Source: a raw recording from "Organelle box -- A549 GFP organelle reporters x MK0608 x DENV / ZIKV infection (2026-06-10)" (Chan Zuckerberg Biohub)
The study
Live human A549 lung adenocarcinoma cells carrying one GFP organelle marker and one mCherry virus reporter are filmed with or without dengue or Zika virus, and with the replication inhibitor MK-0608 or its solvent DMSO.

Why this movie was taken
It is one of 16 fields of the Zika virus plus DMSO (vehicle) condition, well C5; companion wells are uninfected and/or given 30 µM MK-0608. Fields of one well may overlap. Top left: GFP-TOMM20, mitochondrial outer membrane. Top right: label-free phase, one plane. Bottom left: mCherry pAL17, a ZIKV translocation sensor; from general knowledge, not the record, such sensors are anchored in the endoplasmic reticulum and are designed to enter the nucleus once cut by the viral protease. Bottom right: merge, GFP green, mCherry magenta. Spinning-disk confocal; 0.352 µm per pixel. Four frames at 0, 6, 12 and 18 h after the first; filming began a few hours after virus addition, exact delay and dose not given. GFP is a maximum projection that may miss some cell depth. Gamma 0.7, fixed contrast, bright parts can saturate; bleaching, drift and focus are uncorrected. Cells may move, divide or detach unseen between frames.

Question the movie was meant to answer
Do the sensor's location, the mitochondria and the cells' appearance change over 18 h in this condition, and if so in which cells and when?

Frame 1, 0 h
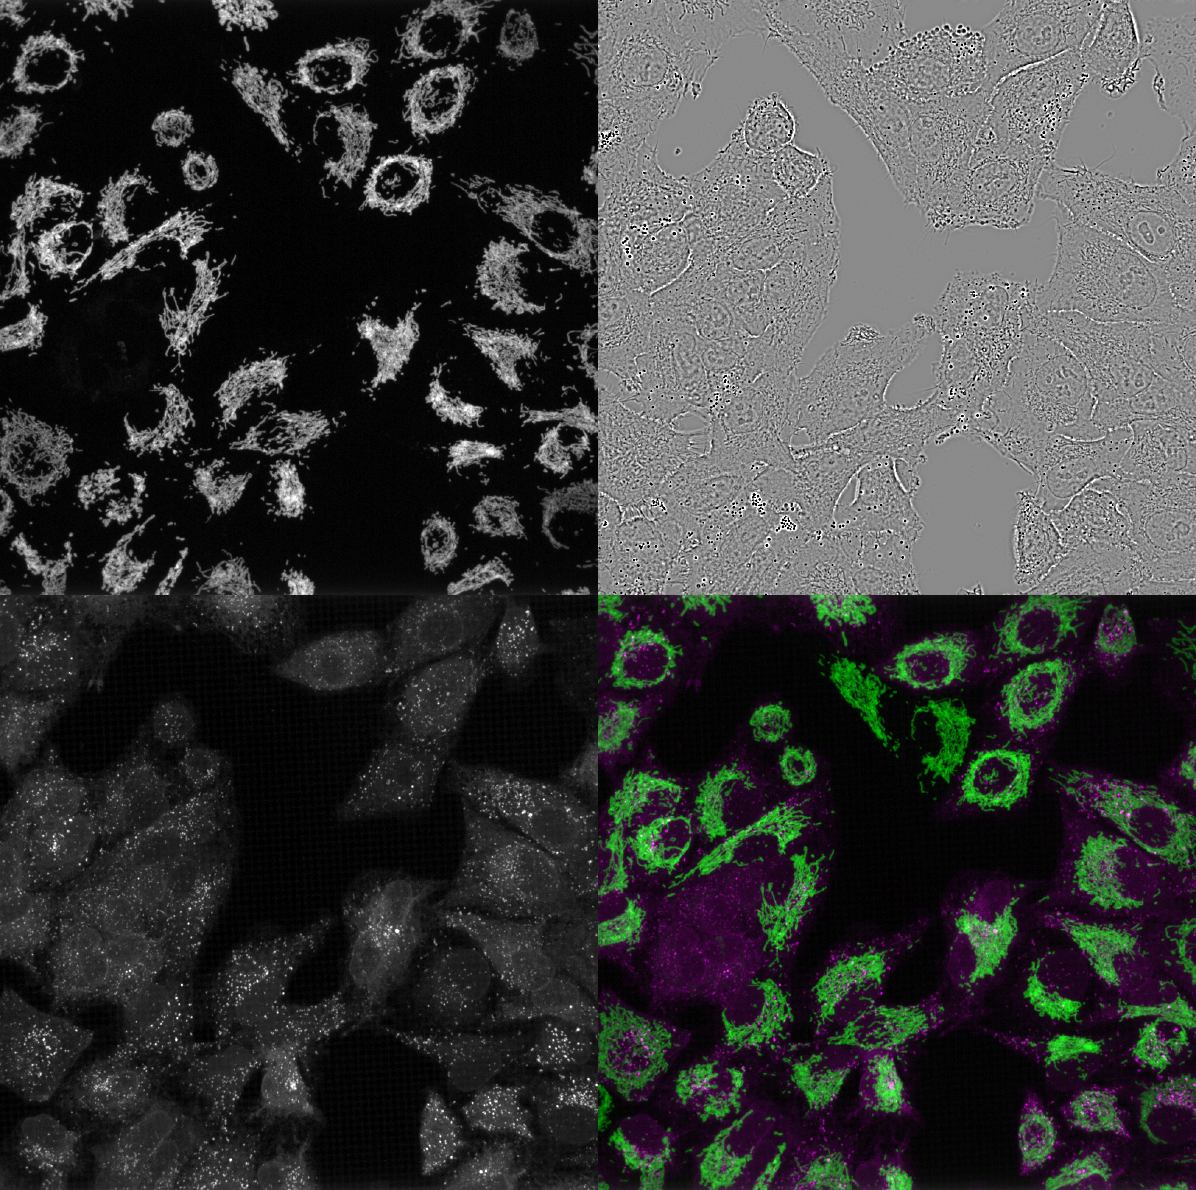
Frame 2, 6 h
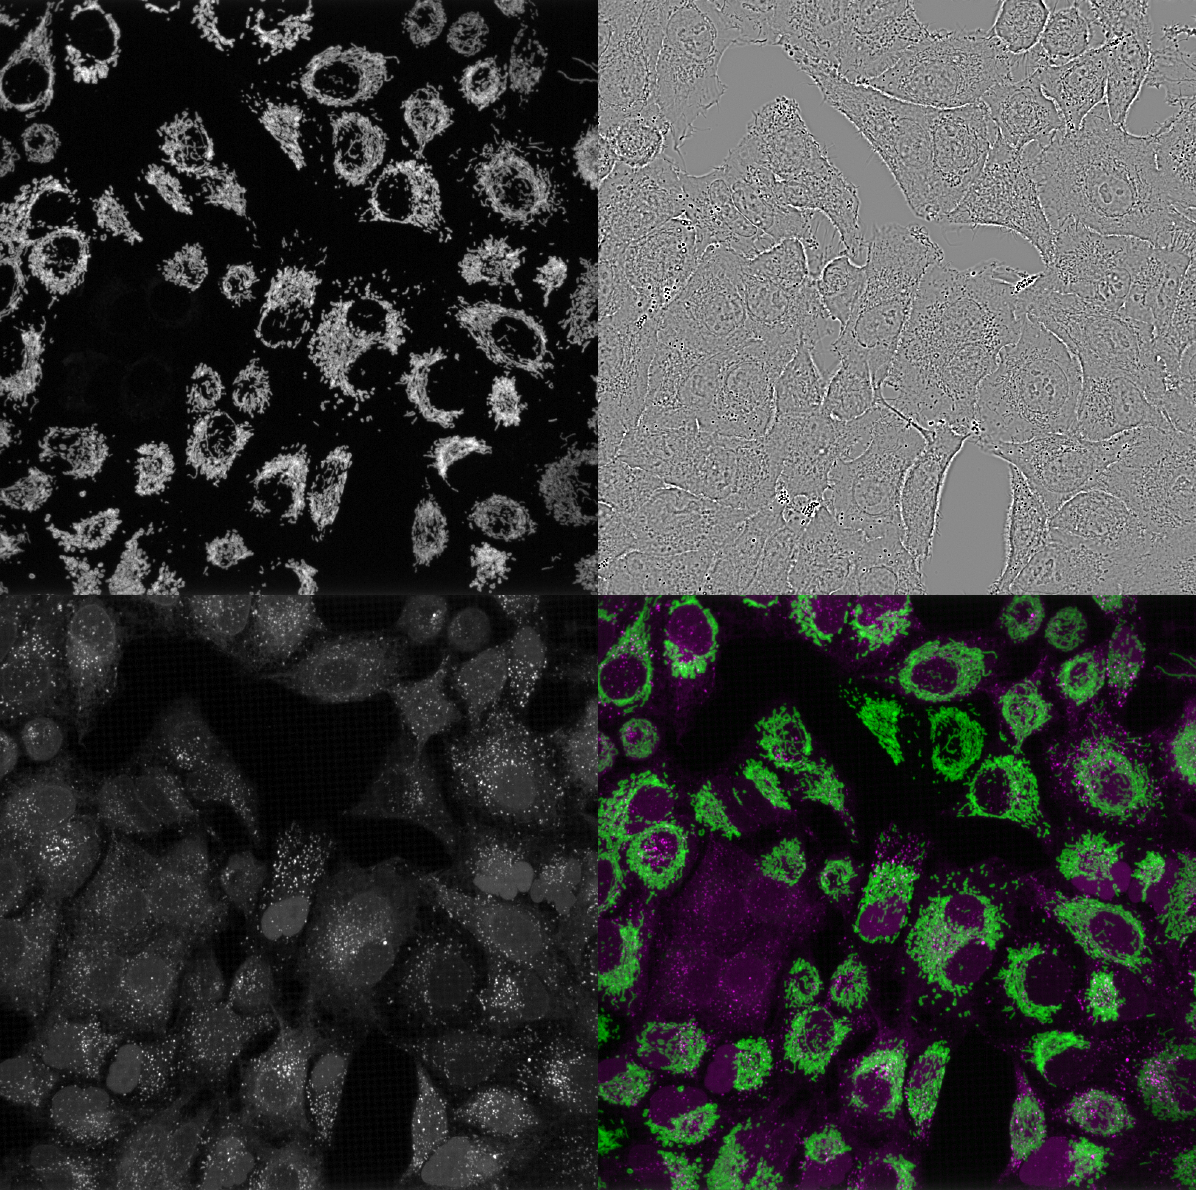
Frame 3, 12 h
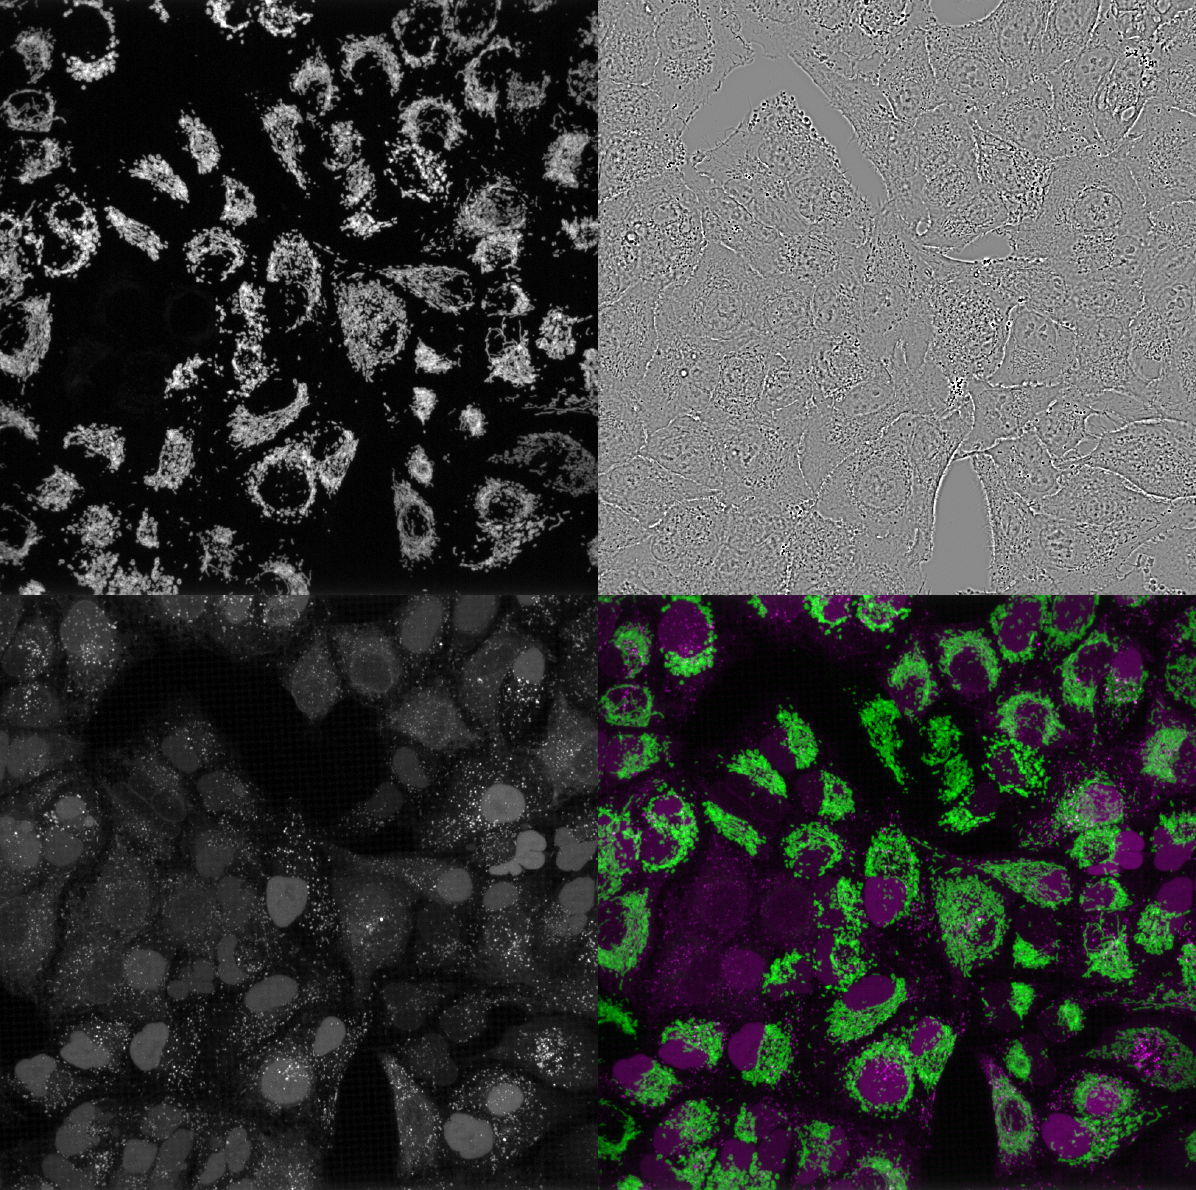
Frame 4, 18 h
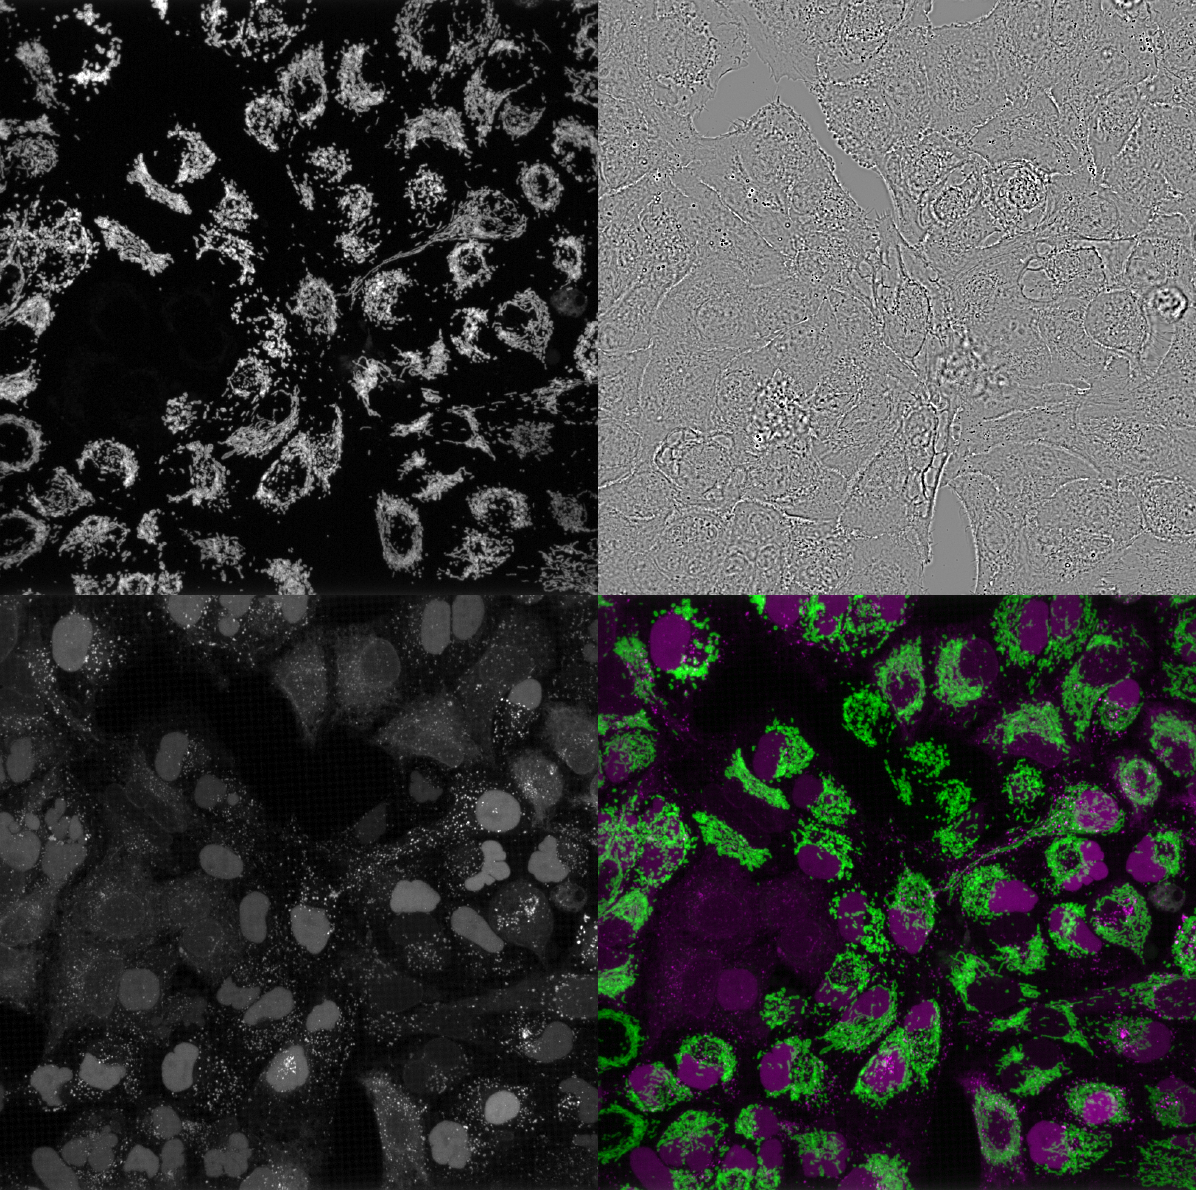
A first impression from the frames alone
Nuclei lobe and notch around a mitochondrial ring early in protease activity, while the cells stay flat. Two right-hand neighbours already have lobed, mCherry-filled nuclei at 6 h. Deeply notched nuclei persist at 12 and 18 h, and one curves around a hollow ring of mitochondria. The paired displacement suggests that an unlabelled body beside the nucleus, probably a viral replication compartment or a reorganized cytoskeletal cage, excludes mitochondria from its core and presses on the nucleus. Zika forms perinuclear toroidal replication compartments in other human cells (PMC13517270). A centrosomal region or division errors could look similar. If real, nuclear notching could be a label-free sign of replication compartment size, with possible effects on lamina and chromatin. Nuclear outlines are only visible once the sensor fills them, so the lobes may predate infection.

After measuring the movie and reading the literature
Zika-positive cells' nuclei become lobed over hours
In one well of Zika-infected lung cells, about half of the nuclei that report viral protease activity are notched or lobed 18 hours into filming, and at least five of 32 traced ones were smooth earlier, but whether virus replication causes this, and what presses on or pulls the nucleus, is untested.

The observation stands; its cause does not. In Zika-infected A549 cells, nuclei filled by the protease sensor are often notched or lobed. Two right-hand neighbours are already lobed at 6 h while the layer is flat, and by 18 h one curves around a ring of mitochondria. The ring is real: GFP is 14.5 at its centre, 137 at about 6 µm and 26 beyond. Its core carries about twice the diffuse mCherry of its surroundings, compatible with membrane holding uncut sensor, but not identified. It is the single clearly hollow example.

At 18 h, 37 of 73 filled nuclei in three fields of this well were lobed, against 2 of 23 in two MK-0608 fields. That is not proof that replication causes lobing. There is one well per condition, automatic solidity did not differ (p=0.19), the field-level comparison is p=0.2, and drug-treated nuclei filled later. Comparing roughly equal times since sensor entry gave 3 of 15 against 2 of 27 (p=0.33), with many exclusions. Uninfected nuclei were too dim to count.

Could the lobes predate infection? Not all: at least 5 of 32 traced lobed nuclei were smooth ovals earlier, including one that became four-lobed without an observed division. Three were lobed when first filled, two followed rounded and possibly dividing cells, and 22 could not be decided. The main pair may themselves be sisters.

Do notches face an organelle cluster? Yes, in 25 of 28 lobed nuclei, but slight concavities of smooth nuclei did so in 17 of 23. This may simply reflect the normal centrosomal side of the cell. Clefts also appear away from any cluster, so a slack envelope or microtubule pulling is as plausible as a pressing body.

The reporter image may be processed or projected, with its depth unspecified; GFP is a maximum projection. Overlapping nuclei can therefore look lobed, and such crops were excluded. Sharp clefts lasting two or three frames make this unlikely for the main cases, though mitochondria lying above or below the nucleus cannot be placed in depth.

The nearest work opened, PMC13288479, shows Zika replication vesicles gathering on one side of the nucleus in A549 cells, without a nuclear-shape measure in the passages read. Toroidal compartments are known in other cells (PMC8699624, PMC13517270). The record has no paper. What may be new is watching single nuclei change shape. A viral compartment is my leading explanation at about 40%, with general envelope or cytopathic change close behind. dsRNA, NS3, lamin, a constitutive nuclear dye in uninfected cells and z-sections would decide it.

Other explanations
1) General envelope slackening, nuclear shrinkage or early cytopathic change, with normal centrosomal organelles in the resulting dents: about 30%. For: convex-side clefts, detached fragments, dying cells at 18 h, mitochondrial side not specific to lobing. Against: lobed pair at 6 h in a flat layer.
2) Faulty or recent mitosis: about 15%. For: the main pair at 6 h lies where one large-nucleus cell stood at 0 h; 2/32 lobed nuclei followed rounded cells. Against: at least 5/32 were smooth interphase nuclei earlier with no daughter seen; divisions inside 6 h gaps could be missed.
3) Pre-existing A549 shape variety revealed by sensor: about 10%. For: odd nuclei at 0 h and in drug wells; 3/32 lobed when first filled; no difference after rough time matching; no countable uninfected baseline. Against: the traced changes.
4) Crowding or time in culture: unseparated from infection time; included in 1 and 3.
5) Projection, overlap or segmentation: about 5% for the main cases. Overlapping nuclei did produce false shapes and were excluded; remaining clefts are sharp and last two or three frames.

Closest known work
Nearest opened: PMC13288479 (passages): WNV and ZIKV replication vesicles cluster on one side of the nucleus at the microtubule-organizing centre of A549 cells, aggresome-like. Same cells, virus and site; fixed staining; no nuclear-lobing measure in passages read. Left as new: following single nuclei from smooth to lobed in live cells.
PMC8699624 (opened, passages): toroidal ZIKV viroplasm with centrosome and microtubules; no nuclear deformation in passages read.
PMC13517270 (opened, passages): NS3 alone builds a compartment-like structure; toroid beside nucleus in SNB-19/HEK293T, as the first reader cited; no nuclear-shape measure in passages read.
PMC10754076 (opened, passages): live ER imaging of perinuclear ZIKV compartments, 50-300 µm2; no notch found in passages read.
Abstract only: PMC2593798 (huntingtin aggregates indent the nuclear envelope); PMC12968617 (vimentin cage); PMC10766649 (SUN2); PMC13751303 (vimentin-cage loss softens nuclei).

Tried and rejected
Loose segmentation picked cytoplasm and puncta; its counts are not used. Stricter edges still failed in uninfected cells. Solidity gave no difference. An initial notch test (18/21 with more GFP than the rest) had no smooth-nucleus null; the null removed its specificity. Time-matched scoring did not support a drug effect. Sensor brightness as driver and a universal hollow ring were rejected.

